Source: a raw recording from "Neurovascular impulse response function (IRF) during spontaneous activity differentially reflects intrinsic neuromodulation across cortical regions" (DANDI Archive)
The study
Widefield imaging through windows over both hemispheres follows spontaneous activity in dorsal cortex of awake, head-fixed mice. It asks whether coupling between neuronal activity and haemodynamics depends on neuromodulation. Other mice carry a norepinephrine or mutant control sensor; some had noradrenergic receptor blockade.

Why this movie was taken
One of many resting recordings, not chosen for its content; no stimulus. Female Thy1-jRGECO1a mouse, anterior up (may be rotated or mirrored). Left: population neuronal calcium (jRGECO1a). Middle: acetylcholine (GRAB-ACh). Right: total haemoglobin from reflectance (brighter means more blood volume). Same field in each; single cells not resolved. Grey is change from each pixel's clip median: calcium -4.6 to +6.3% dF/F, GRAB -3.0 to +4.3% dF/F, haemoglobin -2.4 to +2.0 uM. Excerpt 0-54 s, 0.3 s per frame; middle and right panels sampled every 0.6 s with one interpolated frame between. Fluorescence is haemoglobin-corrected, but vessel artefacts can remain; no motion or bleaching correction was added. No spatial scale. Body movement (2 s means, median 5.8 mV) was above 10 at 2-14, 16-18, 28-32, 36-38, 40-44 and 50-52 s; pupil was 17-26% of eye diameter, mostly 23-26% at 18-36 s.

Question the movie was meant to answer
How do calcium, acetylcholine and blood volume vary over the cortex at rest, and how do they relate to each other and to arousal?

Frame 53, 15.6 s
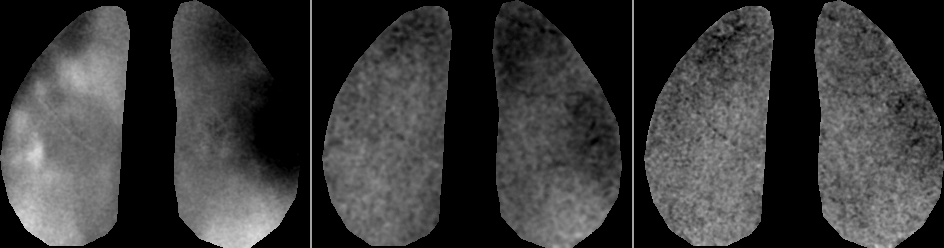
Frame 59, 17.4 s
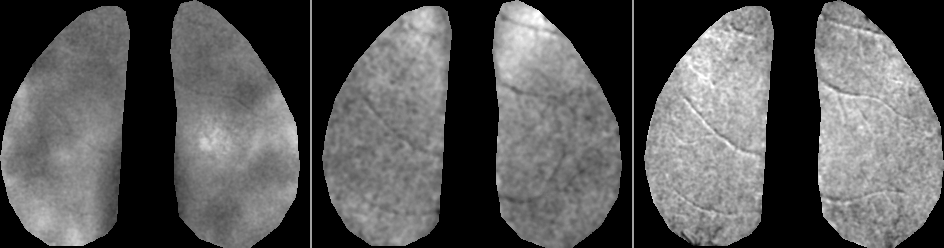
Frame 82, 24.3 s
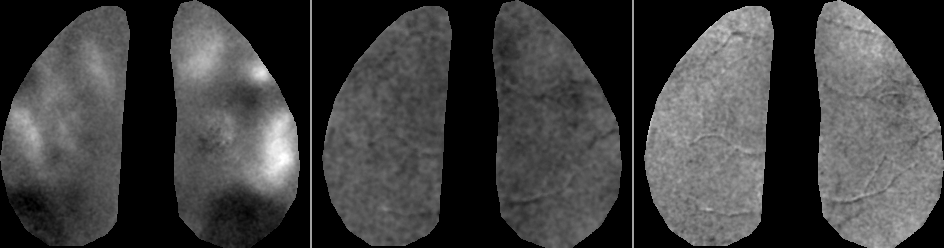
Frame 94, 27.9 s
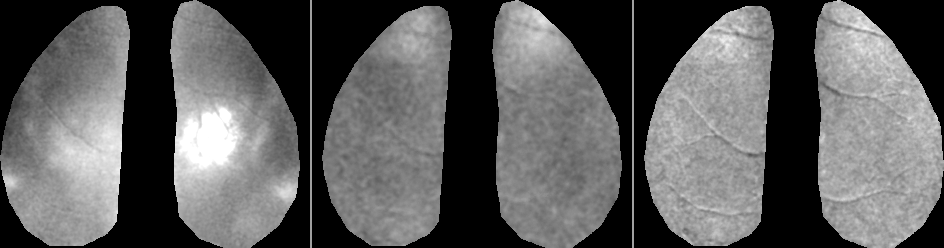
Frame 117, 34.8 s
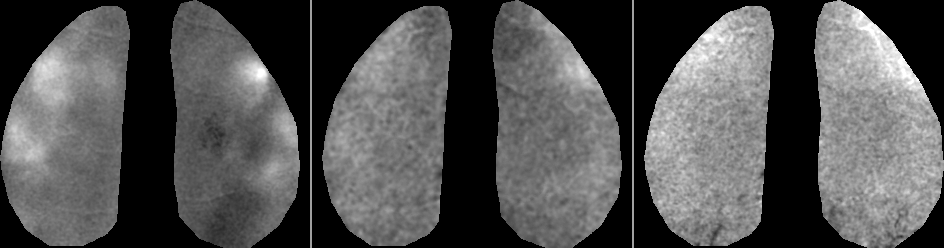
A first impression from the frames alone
Anterolateral edge cortex is a quiet-period network that alternates with the movement-linked central patch. Among the sampled frames, strong foci hugging the anterolateral edge, often bilateral, occur at 15.3, 19.8, 23.1, 24.3, 33.9, 34.8, 44.7 and 46.2 s, all outside the listed movement bouts. In most of these the central patch is low, profoundly so at 44.7 s. The largest central bursts occur in or at the start of bouts, with little edge activity. Frontal GRAB-ACh is near or below its median in these frames. Inference: when the body is still, orofacial or other fine-movement cortex, or an internally generated state, takes over from limb cortex. A rest/move axis across sensorimotor cortex would confound averages that treat it as one region.

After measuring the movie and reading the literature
Edge cortex fluctuates more at rest, already known
In four of four recordings with clear movement, the side and front edges of the mouse cortex fluctuated more when the body was still (not always beyond chance), but in none of six did their average activity rise at rest, and a published study of the same mouse strain already describes this kind of restless activity.

The first reader saw bright anterolateral edges in stillness and central bursts in movement, and inferred a quiet-period network alternating with limb cortex. The cause cannot be tested here: there is no face video, and movement is known only in 2-s means.

The foci exist. They are strong and bilateral at 15.3, 33.9 and 34.8 s, one-sided at two listed times and ordinary at three [17]. Five of the fourteen largest anterior-edge frames lie inside bouts [31]. The central patch does follow movement (r = 0.71, p = 0.001 [17]).

The edge does not do the opposite. Its mean rises significantly in stillness in 0 of 6 movies; in 2 of 6 part of it rises with movement [18]. Raw edge and centre correlate positively here (+0.37) and turn negative (-0.49) only after the cortex-wide signal is removed [17]. If that residual opposition were rest/move switching, it should vanish within a single state. It persists within moving and within still bins in 6 of 6 movies (-0.22 and -0.22 here), including two nearly motionless recordings, although it is somewhat stronger in still bins in two [22]. So a rest/move axis is not needed to explain it.

What changes with movement is fluctuation size. In 4 of 4 movies with clear movement, pixel-level 2-s standard deviation at the edge falls as movement rises: significantly at the lateral margin in 4 of 4, at the anterior margin in 2 of 4, while posterior cortex shows no effect [33]. With region means the counts drop to 3 of 4 and 1 of 4 [33].

Several results go against a purely dismissive reading. Foci measured against the frame median are rarer in bouts beyond chance in 3 of 6 movies [18], and one of four unnormalised definitions in this movie is too (0.12 vs 0.27, p = 0.01) [17]. And my link from variance to bright foci is inference: the brightest tenth of edge frames is not significantly commoner in stillness in any movie [33].

Could processing have made it? Partly. Clip-median subtraction and viewing against the frame exaggerate contrast; global removal pushes distant areas apart, yet this pair is in the lowest 6-12% of distance-matched pairs [22]. Sampling stills favoured the pattern. Depth averaging and the mask border blur area identity; fifty-four seconds per clip limits power.

The closest paper opened, PMC10592480, in the same strain, already reports high-variance anterior-lateral frontal activity at rest, falling around locomotion, with little net activation and no discernible motor output [27][32]. The remaining difference, a clearer effect at the lateral margin, is small. Orofacial movement remains possible for single events [28]. The source abstract does not mention the pattern; the paper could not be found [10][24]. Counts cover six clips from four mice and should not be generalised further.

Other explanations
1. Rest/move switching network (first reader). For: edge-minus-centre falls with movement (sign 6 of 6, significant 3 of 6) [18]; relative foci rarer in bouts in 3 of 6 [18]. Against: edge mean rises in stillness in 0 of 6 [18]; opposition persists inside both states in 6 of 6 [22]; 5 of the 14 largest anterior-edge frames are in bouts [31]. About 0.1.
2. Orofacial or other fine movement with a still body. UNTESTED. For: anterolateral position; anterolateral cortex active with licking in PMC7332290 [28], mouth and forepaw areas in grooming in PMC10592480 [27]. Against, weakly: coarse whisking is not negatively related to edge mean in main (+0.16, +0.33 n.s.) [18]. May explain some events, about 0.35; compatible with the best explanation.
3. Internally generated fluctuation at low arousal. UNTESTED as cause. For: published in this strain [27][32]. Against here: edge SD vs pupil inconsistent (main +0.04 and +0.38; other2 -0.42 and -0.57) [31]. About 0.45 as main source.
4. Window-edge motion or haemodynamic artefact. For: foci hug the mask border; calcium-to-haemoglobin coupling at the anterior edge is absent in main (at most 0.10) and slightly negative in other3 (-0.12) [22]. Against: L~R 0.59-0.89 [31]; foci change shape and place [7]; haemoglobin follows calcium in other5, other4, other6 (0.36, 0.35, 0.47 at 0.6-1.2 s) [22]; motion artefact should be larger in movement, whereas edge SD is smaller [33]. About 0.07.
5. Global-signal removal alone. Explains much of the sign; but the observed pair lies in the lowest 6-12% of distance-matched pairs in 6 of 6 movies [22], low but not extreme.

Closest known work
Nearest: PMC10592480 (Shahsavarani et al. 2023; opened, passages read [27][32], not read in full). Same: awake Thy1-jRGECO1a mice; anterior lateral frontal cortex has high 2-s SD at rest that drops around locomotion with minimal net activation; hindpaw cortex rises with locomotion; resting patterns tend to be bilaterally symmetric; no discernible motor output. Differs: long recordings, tied to sustained rest and lower arousal. Here: accelerometer bins, the effect is clearest at the more lateral margin (4 of 4) and weaker anteriorly (2 of 4), with no consistent pupil link. Left as new: only that small regional difference, and the state-independent edge-centre opposition, which I did not find in the passages read.
PMC10120783 (locomotion preprint; opened, passages read [26]): S1 active in walking; anterior M2 activity raised after spontaneous stopping. No anterolateral rest foci in passages read.
PMC7332290 (opened, passages read [28]): licking engages anterolateral motor cortex; no rest/move alternation in passages read.
PMC13345138 (title and opening only [25], not opened): a lead.

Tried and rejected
- First edge regions [9][13] lay on the medial edges (labels ordered by row, not side); found from peak coordinates in [13], all edge numbers redone [17].
- My earlier statement that larger variance means more bright and more dark edge frames in stillness: tested in [33] and not upheld for bright frames (0 of 6 significant, anterior and lateral). Dark lateral frames are commoner in stillness in 2 of 6 (main p=0.05, other2 p=0.01). Withdrawn as a shown cause.
- Post-movement rebound: no delayed edge peak (raw 0.28 at zero lag, at most 0.17 later) [17]; movement timing is known only in 2-s bins, so a shorter rebound is not excluded.
- Arousal link: pupil vs edge SD inconsistent [31].
- SD test ignoring autocorrelation [31] replaced by phase-randomised, region- and pixel-level tests with frontal and posterior controls [33]. Thresholds and regions were several; no multiple-comparison correction.
- Not testable: licking, chewing, respiration, face video, full runs.

